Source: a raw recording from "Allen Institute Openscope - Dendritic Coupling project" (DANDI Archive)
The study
Awake, head-fixed mice, free to run on a wheel, watch Gabor-patch sequences or natural movies while two depths of a visual cortical area are imaged at once. It asks whether coupling between apical dendrites and cell bodies depends on how well visual input matches predictions.

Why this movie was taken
It is one of many sessions, here with regular sequences and no violations; it was not chosen for what it shows. Male mouse 690226 (Cux2-CreERT2;Camk2a-tTA;Ai93, 125 days old), primary visual cortex. Layer 2/3 pyramidal neurons express GCaMP6f (brighter when calcium rises with activity). Left: nominal 50 µm, aimed at apical dendrites, possibly with upper somata. Right: nominal 188 µm, aimed at cell bodies. Bright cells can ghost at the same spot in the other panel. Blank screen 0 to 9.8 s, then Gabor sequences to 50.1 s (four 0.3 s images, 0.3 s blank, every 1.5 s). Mean running speed is 2 to 19 cm/s until 32.5 s, 0 to 1 from 32.5 to 40 s, then 14 to 28. Motion-corrected and denoised by the authors; three 9.5 Hz frames averaged (about 0.31 s per frame), so single images are barely resolved. Contrast is fixed but separate per panel; scale not recorded; orientation may be rotated or mirrored.

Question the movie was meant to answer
How does activity at each depth vary over time, with the visual stimulus and with running?

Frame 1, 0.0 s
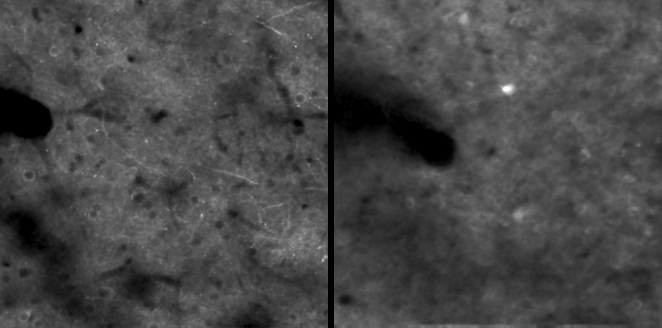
These are layer 2/3 pyramidal neurons in primary visual cortex, sampled where their apical dendrites branch and, deeper, where their cell bodies sit. Visual drive from thalamus and layer 4 arrives mainly on the basal and proximal dendrites, while feedback and neuromodulatory inputs are prominent near the surface. Spikes, and local dendritic events, let calcium in, and GCaMP6f reports this within a fraction of a second but decays more slowly. The experiment asks how the two compartments follow regular Gabor sequences and running, which is known from other work to raise gain in many V1 neurons.

At present the screen is blank and the network is sparsely active. In the deeper plane one soma is bright, probably from recent firing, and a few others are faintly raised above a diffuse neuropil of unresolved processes. The shallow plane holds thin dendrite- or axon-like fibres and puncta, plus some ring-shaped somata whose nuclei exclude the indicator, so its signal will not be purely dendritic. Blood vessels contain no GCaMP and absorb light; the large one at the edge of both planes probably descends obliquely. Small dark holes are likely unlabelled cells or capillaries. One frame cannot separate activity from resting expression.

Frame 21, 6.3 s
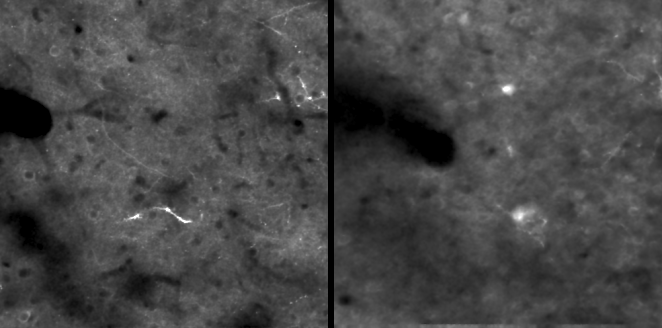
Single neurons are firing or spiking in their dendrites one after another while the screen is blank, so this activity is internally generated, perhaps helped by running, rather than driven by Gabors. Near the surface, a long forked dendrite, several scattered segments and a Y-shaped branch light up together at 3.2 s and have mostly faded by 4.1 s. Such joint filling suggests back-propagating spikes or a regenerative dendritic event, more than scattered synaptic input, though the branches may belong to more than one cell. No deep soma brightens with them, but their parent soma could lie outside this plane. As they fade, a separate pair of segments near the lower vessel flashes at 3.8 to 4.1 s.

By 5.4 s, two other dendritic groups are active and by 6.3 s they are brighter. In the deeper plane, a soma that had dimmed since the start now brightens with thin processes around it, probably its own dendrites. It climbs in step with one of the shallow groups, which lies almost directly above it. The deep signal has the outline of a soma with fine processes, not of the branches, so a ghost is unlikely. One shared event does not yet show they are one neuron.

The persistently bright soma has not decayed, so high resting calcium or strong indicator expression now seems likelier than recent firing.

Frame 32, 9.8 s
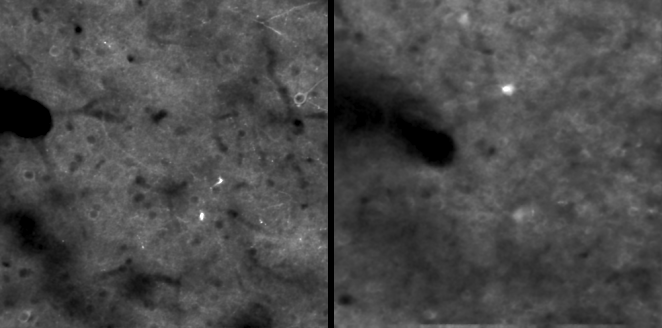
Activity keeps moving from one small set of neurons to another. The shallow branches active at 6.3 s have largely faded by 7.6 s, as two other branch groups light up nearby; these last through 8.2 s, then fade. The deep soma instead dims gradually over about three seconds. The thin processes around it were already faint by 6.9 s. That fits faster calcium clearance in thin dendrites, which have more membrane per volume, but it also weakens my earlier assignment: they could belong to another cell.

At 8.5 s another deep soma brightens briefly, while a shallow patch elsewhere does the same, so coincidence alone does not show coupling. From about 8.5 s a ring-shaped soma in the shallow plane brightens, and by 9.8 s the process leaving it is clear, probably because the cell has fired.

Two compact shallow profiles, perhaps thick dendrites seen in cross-section, are bright at 9.8 s. This is the Gabor onset, so one frame cannot tie them to the stimulus. The persistently bright soma stays unchanged.

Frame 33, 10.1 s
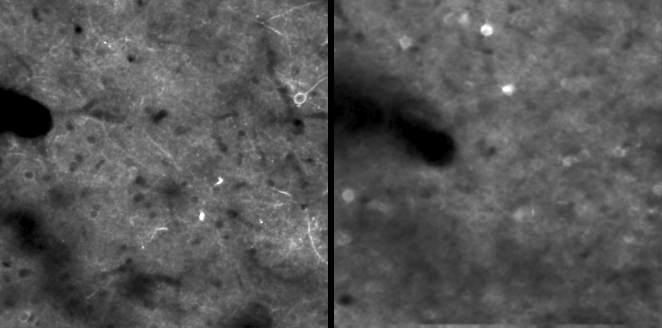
The whole layer 2/3 network now switches on, replacing the one-group-at-a-time pattern of the blank period. Within one frame of the first Gabor onset, about eight deep somata brighten, one strongly and others more weakly across the plane, where only a few had risen in the previous ten seconds. Near the surface, separate dendritic segments light up. The neuropil between them also rises by about a quarter across both planes, measured above the dark level of the vessel. In other mouse V1 recordings the neuropil pools many axons and dendrites and answers visual stimuli more reliably than single somata [PMC5519560], so this broad step probably reports synaptic and axonal activity as well as local spikes.

This spread and timing fit a visually evoked volley. Mean running speed is similar before and after the onset (17 then 15 cm/s), so faster running is an unlikely cause, though a brief arousal response to the new stimulus remains possible. Somatic spikes probably invade apical branches, while local synaptic or dendritic events could add to the shallow signal. At 0.3 s per frame, neither compartment can be said to lead, and no branch can be matched to a soma.

The shallow ring-shaped soma brightens further, but its rise began before the Gabors. The persistently bright deep soma does not visibly join, although saturation could hide a response.

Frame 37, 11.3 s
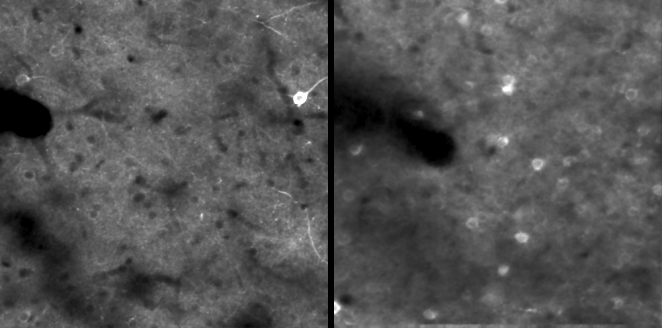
Layer 2/3 somata are being recruited in turn, so the first Gabor response looks less like the single volley I described and more like successive, partly overlapping ensembles. In the deeper plane, the soma most strongly activated at onset fades by 10.7 s, as another peaks and then declines; several more brighten at 11.0 s, and a further one at 11.3 s. Known orientation and position tuning in V1 would let each Gabor drive different neurons, though response delays, offset responses or chance could also produce this order. One sequence cannot decide; recurrence in the same order would.

Near the surface, the compact profiles and the branch-filled neuropil patch fade while deep recruitment continues, so the two depths do not simply track each other. The shallow ring-shaped soma surges at 10.4 s along with its processes, probably a burst, then begins to decline. The faint deep ring appearing at its matching spot is probably its ghost, not a coupled neuron.

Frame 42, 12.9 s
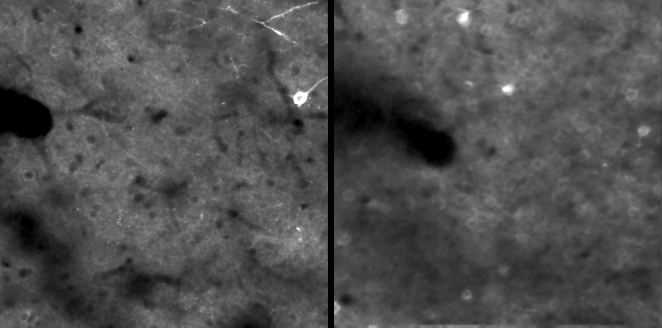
The deep population is now going quiet toward the end of the second Gabor sequence, which began around 11.3 s, and a smaller set of cells joins near the third onset at 12.8 s. Somata peaking at 11.3 to 11.7 s have mostly faded by 12.3 s, and the surrounding neuropil dims with them, suggesting less shared synaptic and axonal activity. Single somata still light up in turn at 12.0, 12.3 and 12.6 s. One deep soma brightens at 11.7 s, fades, then brightens again at 12.9 s, hinting at sequence locking, but two events are too few. Another, brightening by 12.0 s, stays high through the 12.5 to 12.8 s blank, so recruitment is not uniform.

Near the surface, a curved dendrite peaks at 11.7 s, a separate segment at 12.3 s, and a branching arbor lights up strongly at 12.9 s, when few deep somata respond. Its parent cell may lie outside the deep plane.

The shallow ring-shaped soma stays bright, so the decline I reported was not sustained; repeated firing or saturation could explain that.

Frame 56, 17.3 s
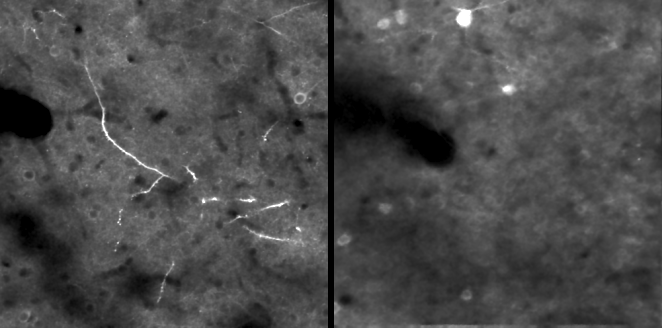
A layer 2/3 arbor near the surface fills with calcium across many branches at once. It is the same forked dendrite and scattered segments that lit together at 3.2 s on the blank screen, so its events do not need a Gabor. The branches stay near baseline until about 15.8 s, rise from 16.4 s, level off at 16.7 to 17.0 s and roughly double at 17.3 s. Two steps within about a second suggest repeated bursts with growing dendritic calcium entry. The same set joining twice suggests one neuron whose branches leave and re-enter the plane. The Y-shaped branch lit at 3.2 s does not take part now, so it probably belongs to another cell, although in slices back-propagating spikes can fail to raise calcium in particular layer 2/3 branches [PMC8979587]. A deep soma strengthens over the same final second and its fine processes appear, but it has been bright since about 12 s and no connecting trunk is visible, so it is only a weak candidate parent.

The shallow ring-shaped soma is bright at 12.9, 14.5 and 15.8 s and dimmer between, close to the 1.5 s sequence rhythm. This favours repeated, perhaps stimulus-locked firing over simple saturation. It is much dimmer at 17.3 s, just as another sequence begins.

Other deep somata still light up in turn, while the branched arbor active at 12.9 s is still strong at 14.5 s and then fades.

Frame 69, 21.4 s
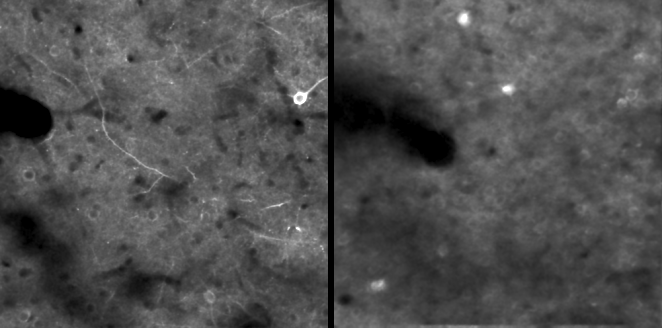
The layer 2/3 network falls quiet while the large forked arbor keeps firing in discrete events. Mean running drops to about 2 cm/s from 17.5 to 20 s, and over the same stretch the neuropil at both depths sinks to about its blank-screen level although Gabors continue. Most deep somata have faded by 18.6 s and almost none newly brightens. This is what lower arousal would produce, but a declining response to repeated sequences is also possible.

The arbor's branches stay lit from 17.3 to about 18.3 s, fade together by 19.5 s, relight together by 20.2 s and have largely faded by 21.4 s. This repeat strengthens the single-neuron reading and points to bursts invading all its branches or a widespread dendritic spike. Its activity does not follow that of the network around it. The deep soma I proposed as parent now looks less likely: it stays bright after the arbor fades, then dims rather than rising at 20.2 s.

A second set of shallow dendrites also lights up at 20.2 s, and a nearby ring-shaped soma flashes at 19.2 and 20.8 s.

The other shallow ring-shaped soma stays dim through the slow spell, past two sequence onsets, then surges with its thick process at 21.4 s, late in a sequence, as neuropil jumps at both depths and a few deep somata brighten. Reduced arousal could therefore explain its silence, but the late surge still weakens my case for rhythmic locking.

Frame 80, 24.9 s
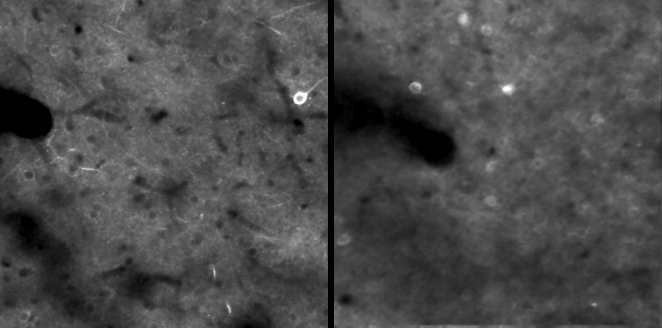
Two sets of shallow layer 2/3 branches now give the best candidates so far for cross-depth coupling. Two segments and a tiny profile in the deeper plane peak together at 22.1 s, return close to baseline, and rise together again at 24.9 s. The deep profile is offset sideways from the segments, so it is unlikely to be their ghost. It is probably an oblique apical trunk of the same neuron, filled by back-propagating spikes or a widespread dendritic spike. Both events fall about 0.1 to 0.3 s after sequence onsets, but the onset at 23.3 s evokes neither. In the second set, the branches active at 6.3 s relight at 22.7 s, and the deep soma directly beneath them brightens weakly in the same frame. It again shows its own soma-and-process outline, not that of the branches. A second shared event makes one neuron more likely.

Other shallow segments flash at 24.3 s, while deep somata keep taking turns. One of them repeats its timing: it rises at 13.2, 14.5, 22.1, 23.6 and 24.9 s, each within about 0.4 s of a sequence onset, though at very different strengths and with other sequences skipped. That is the clearest hint yet that a neuron is driven by one part of the sequence, with a response that varies from pass to pass.

The shallow ring-shaped soma stays bright as its process fades, consistent with faster dendritic clearance.

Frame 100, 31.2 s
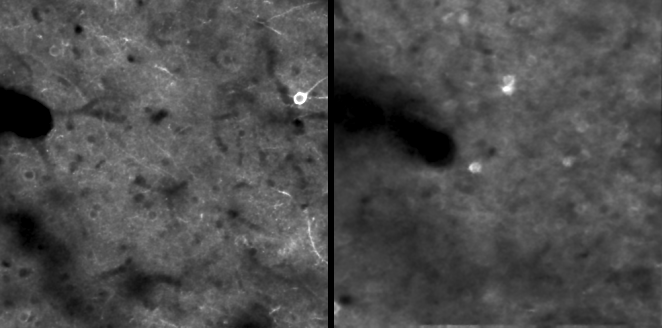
Part of the layer 2/3 population now recurs as a group at a fixed point in the sequence. Two deep somata brighten weakly at 28.0 s and more strongly at 31.2 s, about 0.2 and 0.4 s after sequence onsets, and are not raised at 27.1, 29.0 or 30.3 s. One of them also rose about 0.3 s into the very first sequence. A shallow segment and a curved dendrite light up at 28.0 and 31.2 s too. The growth from 28.0 to 31.2 s could simply reflect GCaMP6f still rising at the earlier moment. This suggests shared visual drive to both depths, but not that these dendrites belong to those somata. The sequence beginning near 29.3 s is skipped, so the response is not obligatory.

Another deep soma answers late instead, at 29.0 and 30.6 s, as it did at 11.0 s, each about 1.2 to 1.3 s after an onset. A point-like shallow profile, offset sideways from it, flashes at the same moments and may be its apical dendrite cut across.

The shallow ring-shaped soma surges at 28.0, 29.6 and 31.2 s, partly reviving my sequence-locking idea. Other activity falls elsewhere in the cycle: branches beside the vessel, lit at 24.9 s, relight at 29.0 s, and a deep soma peaking at 26.5 s fades over about two seconds. Beside the persistently bright soma, a separate ring-shaped neighbour becomes active by 30.3 s.

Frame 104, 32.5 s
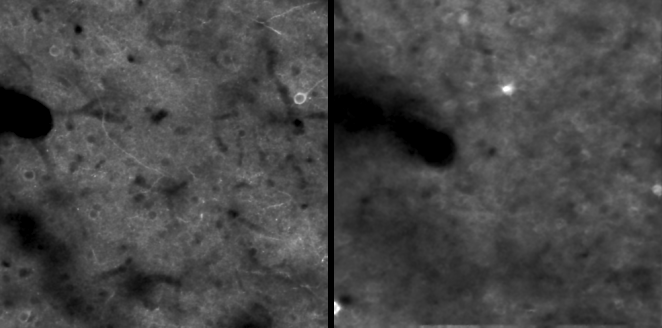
The ensemble recruited early in the last sequence is now shutting down, with no clear re-recruitment by the next onset, near 32.3 s. The curved dendrite and its companion segment fade mostly by 31.8 s, as do the two deep somata. The shallow ring-shaped soma holds until about 31.8 s, then dims steeply, its thinner process fading first. This looks like firing stopping and calcium being cleared, fastest in thin processes.

At 32.5 s, about 0.2 s into the new sequence, none of these has rekindled, although they were already raised at a similar phase at 28.0 s. These cells therefore answer some sequences and skip others, unless this response is simply late.

The late-responding deep soma does recur: it brightens at 32.1 s, as at 29.0 and 30.6 s, again with its point-like shallow partner. Three sequences in a row at the same late phase make chance less likely. They favour drive by the last Gabor or its disappearance, and a soma and dendrite of one cell.

Other cells take over: shallow segments flash at 31.5 and 31.8 s, a long thin process stays lit through 32.5 s, and a deep soma at the plane's edge brightens at 32.5 s. Neuropil also dims at both depths. Running stops around now, so falling arousal may contribute, but the usual decline late in a sequence could explain it too.

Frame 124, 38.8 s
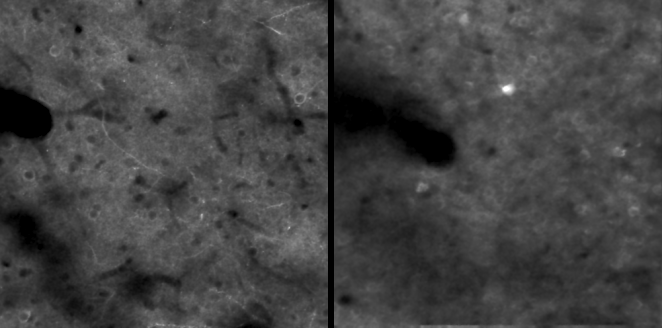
The layer 2/3 network is subdued while the mouse is still, with neuropil slightly below its blank-screen level at both depths, yet the large forked arbor keeps firing, so running is not required for its events. Its scattered segments rise together by 34.7 s, peak at 35.0 s, fade through 36.6 s, rise again at 37.5 s, peak more weakly at 37.8 s and are nearly back to baseline at 38.8 s. The same branches joining again strengthens the single-neuron reading, probably through back-propagating bursts or a widespread dendritic spike. The peaks fall about 1.0 to 1.2 s after onset, whereas those at 17.3 and 20.2 s fell near the sequence boundary, which argues against a fixed drive from one image.

Beside the persistently bright deep soma, another soma with fine processes flashes at 35.0 s, at the arbor's peak. It does not rise at 37.8 s and was silent in the arbor's earlier events, so it is unlikely to be the parent.

Visual drive has not vanished. Two deep somata brighten about 0.3 s after the onset of two successive sequences, at 35.6 and 37.2 s, and one of them belonged to the early-responding group seen at 28.0 and 31.2 s. Two more rise by 38.8 s. Two shallow segments near the lower vessel flash at 36.2 to 37.2 s, as they did around 3.8 s. The shallow ring-shaped soma stays dim throughout, as in the slow spell near 19 s. Low arousal could explain the quiet, but these are short pauses.

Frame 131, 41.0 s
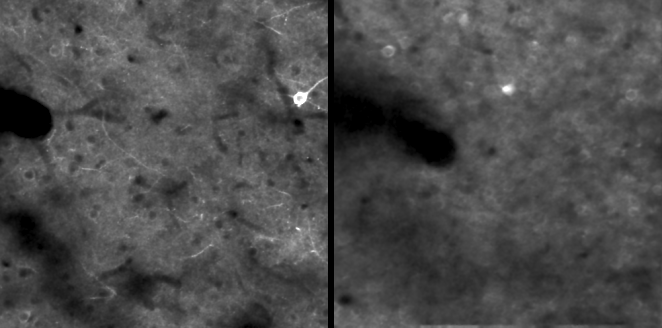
The shallow layer 2/3 ring-shaped neuron, silent through the pause, now fires what is probably a strong burst. It is still dim at 39.7 s, clearly raised at 40.3 s, and intense by 40.7 s, when calcium also fills its thick process and makes thinner ones visible. This fits spikes spreading into the dendrites, though thin processes may simply become detectable later. A sequence starts near 39.8 s and running resumes about 40.0 s, so visual drive and arousal cannot be separated. Its silence at earlier onsets while still suggests that running-related gain may have helped.

Separate shallow dendrites, most of them well away from this soma, light up at 40.7 s, and more branches join by 41.0 s. The deep plane does not surge equally: two somata raised at 38.8 s fade quickly, and one ring-shaped soma strengthens only at 41.0 s. Its faint shallow counterpart does not visibly rise, favouring a real deep response. The new deep ring matching the bursting soma is probably a ghost.

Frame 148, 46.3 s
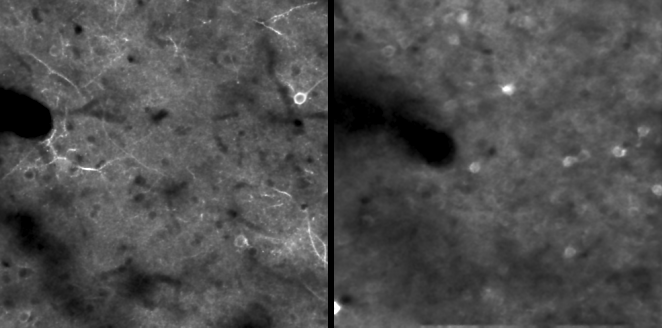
Part of the layer 2/3 population follows the Gabor sequence at both depths while the mouse runs fast. Branches beside the large vessel fill with calcium at 41.9 s, more weakly at 43.5 s and strongly at 46.3 s, each about 0.5 to 0.7 s after a sequence onset, and are faint at 42.9, 44.4 and 45.4 s. One deep soma, with a small companion profile, begins to rise with them, and both stir only slightly at 44.8 s. This is the soma that rose at 10.1, 28.0 and 31.2 s, again about 0.2 to 0.5 s into the sequence. Its phase is thus consistent across the recording while its strength varies, which suggests drive by an early Gabor. Common input explains the match as well as dendrite-soma coupling does, since soma and branches lie far apart with no visible link.

A better coupling candidate recurs at 42.2 to 42.5 s: the shallow branches lit at 6.3 and 22.7 s brighten again, and so, weakly, does the soma directly beneath them. This third shared event strongly favours one neuron. The large forked arbor also relights at 42.2 s, but weakly.

Other neurons keep different timing. A cluster of deep somata, including the ring that strengthened at 41.0 s, begins to rise at 42.5 s, before the 42.8 s onset, so late activity in the preceding sequence probably drives it; it peaks around 42.9 s and then fades. The shallow ring-shaped soma surges again at 43.5 s and rises more modestly at 46.3 s.

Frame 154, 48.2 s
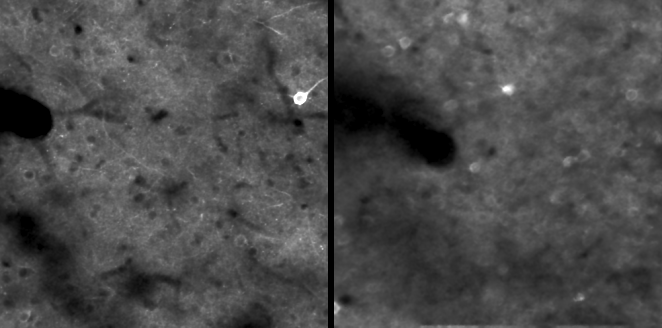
The sequence locking I favoured in the branches beside the large vessel fails its next test. They fade within a frame or two of 46.3 s and stay faint at 47.9 s, about 0.6 s after the 47.3 s onset, when they should have filled again. Yet several layer 2/3 somata do recur on time: the deep soma with a small companion, another deep soma near the vessel that joined it at 28.0 and 31.2 s, and a shallow ring-shaped soma are raised at 46.3 s, dim, and brighten again by 47.9 s. Somatic drive can therefore repeat without those branches, favouring partly separate control or simply different cells.

The main shallow ring-shaped neuron stays moderately bright until 47.6 s, then surges at 47.9 s as its thick process fills, probably a burst; the faint deep ring at its matching spot is likely a ghost. Two neighbouring deep somata brighten by 47.0 s, late in the sequence, as they did from 42.5 s. One peaks at 47.3 s, the other about 0.3 s later, so even neighbours differ in timing.

The large forked arbor relights at 47.0 s and is dim again within a frame or two, much weaker than its events near 17, 20 and 35 s, so it can fire during fast running but probably with a smaller burst. A separate beaded process, perhaps an axon, flashes at the same moment.

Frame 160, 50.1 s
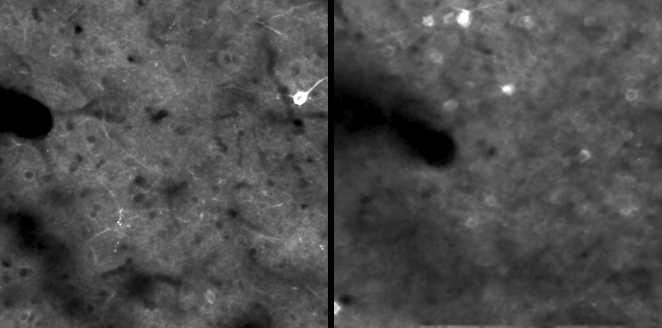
Layer 2/3 somata fire in quick succession through the last Gabor sequence, which begins near 48.8 s. In the deeper plane, one soma beside the vessel is raised at 49.2 s and fades. Two more, one near the vessel tip and one on the opposite side of the plane, jump by 49.5 s and are mostly down by 50.1 s. A third, in a close pair, climbs to a strong peak at 49.8 to 50.1 s, with a fine process visible, so it may be bursting.

The main shallow ring-shaped neuron dims by 48.8 s, then surges by 49.5 s as its process refills, about 0.6 to 0.7 s after onset, much as in the previous sequence. Over the whole recording, however, its surges fall at many points of the cycle, so a slow drift of repeated bursts during running explains them as well as locking does. The two early-responding deep somata that recurred at 47.9 s stay faint. They keep their phase when they respond, but they skip this sequence.

A row of shallow puncta lights up from 49.5 s, and fine branches join by 50.1 s. These are probably axonal boutons or a spiny dendrite; no deep parent can be identified.

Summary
Layer 2/3 pyramidal neurons combine visual drive, feedback and state signals. Their spikes and dendritic events let in calcium, which GCaMP6f reports. During the blank screen (0 to 9.8 s) shallow branches fired one group after another while deep somata were almost silent. At the first Gabor onset (10.1 s) about eight deep somata, several shallow branches and the neuropil at both depths rose within one frame, the neuropil by about a quarter and decaying over several seconds. Different somata then took turns. Later sequences recruited changing subsets, but some neurons kept a fixed phase: one deep soma rose about 0.2 to 0.5 s after onset at 10.1, 28.0, 31.2, 41.6, 43.2, 46.3 and 47.6 s, and another about 1.2 to 1.3 s after onset at 11.0, 29.0, 30.6, 32.1 and 48.5 s. Activity sank in two lulls, when running was slow (about 17.5 to 20 s) and when it stopped (32.5 to 40 s). The main shallow ring-shaped soma was dim in both and surged after each, at 21.4 and 40.7 s. Thin processes often faded before somata, consistent with faster calcium clearance.

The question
Largely answered as correlation, not as cause. Stimulus: calcium rises in deep cells went from about 0.4 per second across the plane on the blank screen to about 5 per second with Gabors and running; shallow rises went from about 3 to 6. The deep plane therefore depends more on patterned input. Locking to the 1.5 s sequence is real but limited to a minority of cells, which keep their phase and skip many sequences. The ring-shaped soma is not locked. Running: deep rises fell to about 1.5 per second in the two lulls and shallow rises to about 4, and neuropil brightness at both depths tracked running speed after 15 s (correlation above 0.8). Other work also finds stronger layer 2/3 responses during running, more so with visual stimulation than in darkness [PMC5030095]. Stillness does not abolish visual drive: two somata still followed successive onsets at 35.6 and 37.2 s, and in another recording this mouse, sitting still, gave a clear response to each sequence. With two lulls, adaptation and arousal cannot be separated. Depth: neuropil moves together at both depths, but individual branches and somata mostly do not. Coupling within a neuron is likely in a few cases, though no trunk was traced.

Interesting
1. A deep soma and the branches almost directly above it shared all three branch events, at 5.4 to 6.3, 22.7 and 42.2 s. Each time the deep signal had the outline of the soma and its own processes, so a ghost is unlikely. This is the best soma-dendrite pair here, and the event sizes differ between compartments. Confidence that they are one neuron is moderate to high. The late-responding soma with its point-like shallow partner (11.0, 29.0, 30.6, 32.1 s) and the two segments with a tiny deep profile (22.1 and 24.9 s) are further candidates. A z-stack tracing and event-by-event comparison over the full session would test them.

2. The large forked shallow arbor lit across the same scattered segments at 3.2, 17.3, 20.2, 35.0 and 37.8 s, and weakly at 42.2 and 47.0 s, with no consistent deep partner and no fixed phase. It fired on the blank screen, in both lulls and weakly during fast running, so it follows neither stimulus nor network state simply. I am confident that it is one neuron, but unsure whether back-propagating bursts or widespread dendritic spikes fill it. Widespread correlated tuft events are usual in layer 5 neurons of V1 [PMC6974354]. Imaging soma and tuft together at higher speed would decide.

3. The main shallow ring-shaped neuron was dim through most of the blank period, although the mouse was running, and through both lulls, although Gabors continued. It fired strongly when the two coincided, as if visual drive were gated by arousal. Confidence is moderate, with two lulls. Many run and rest bouts with pupil tracking, and the same images in both states, would test it.

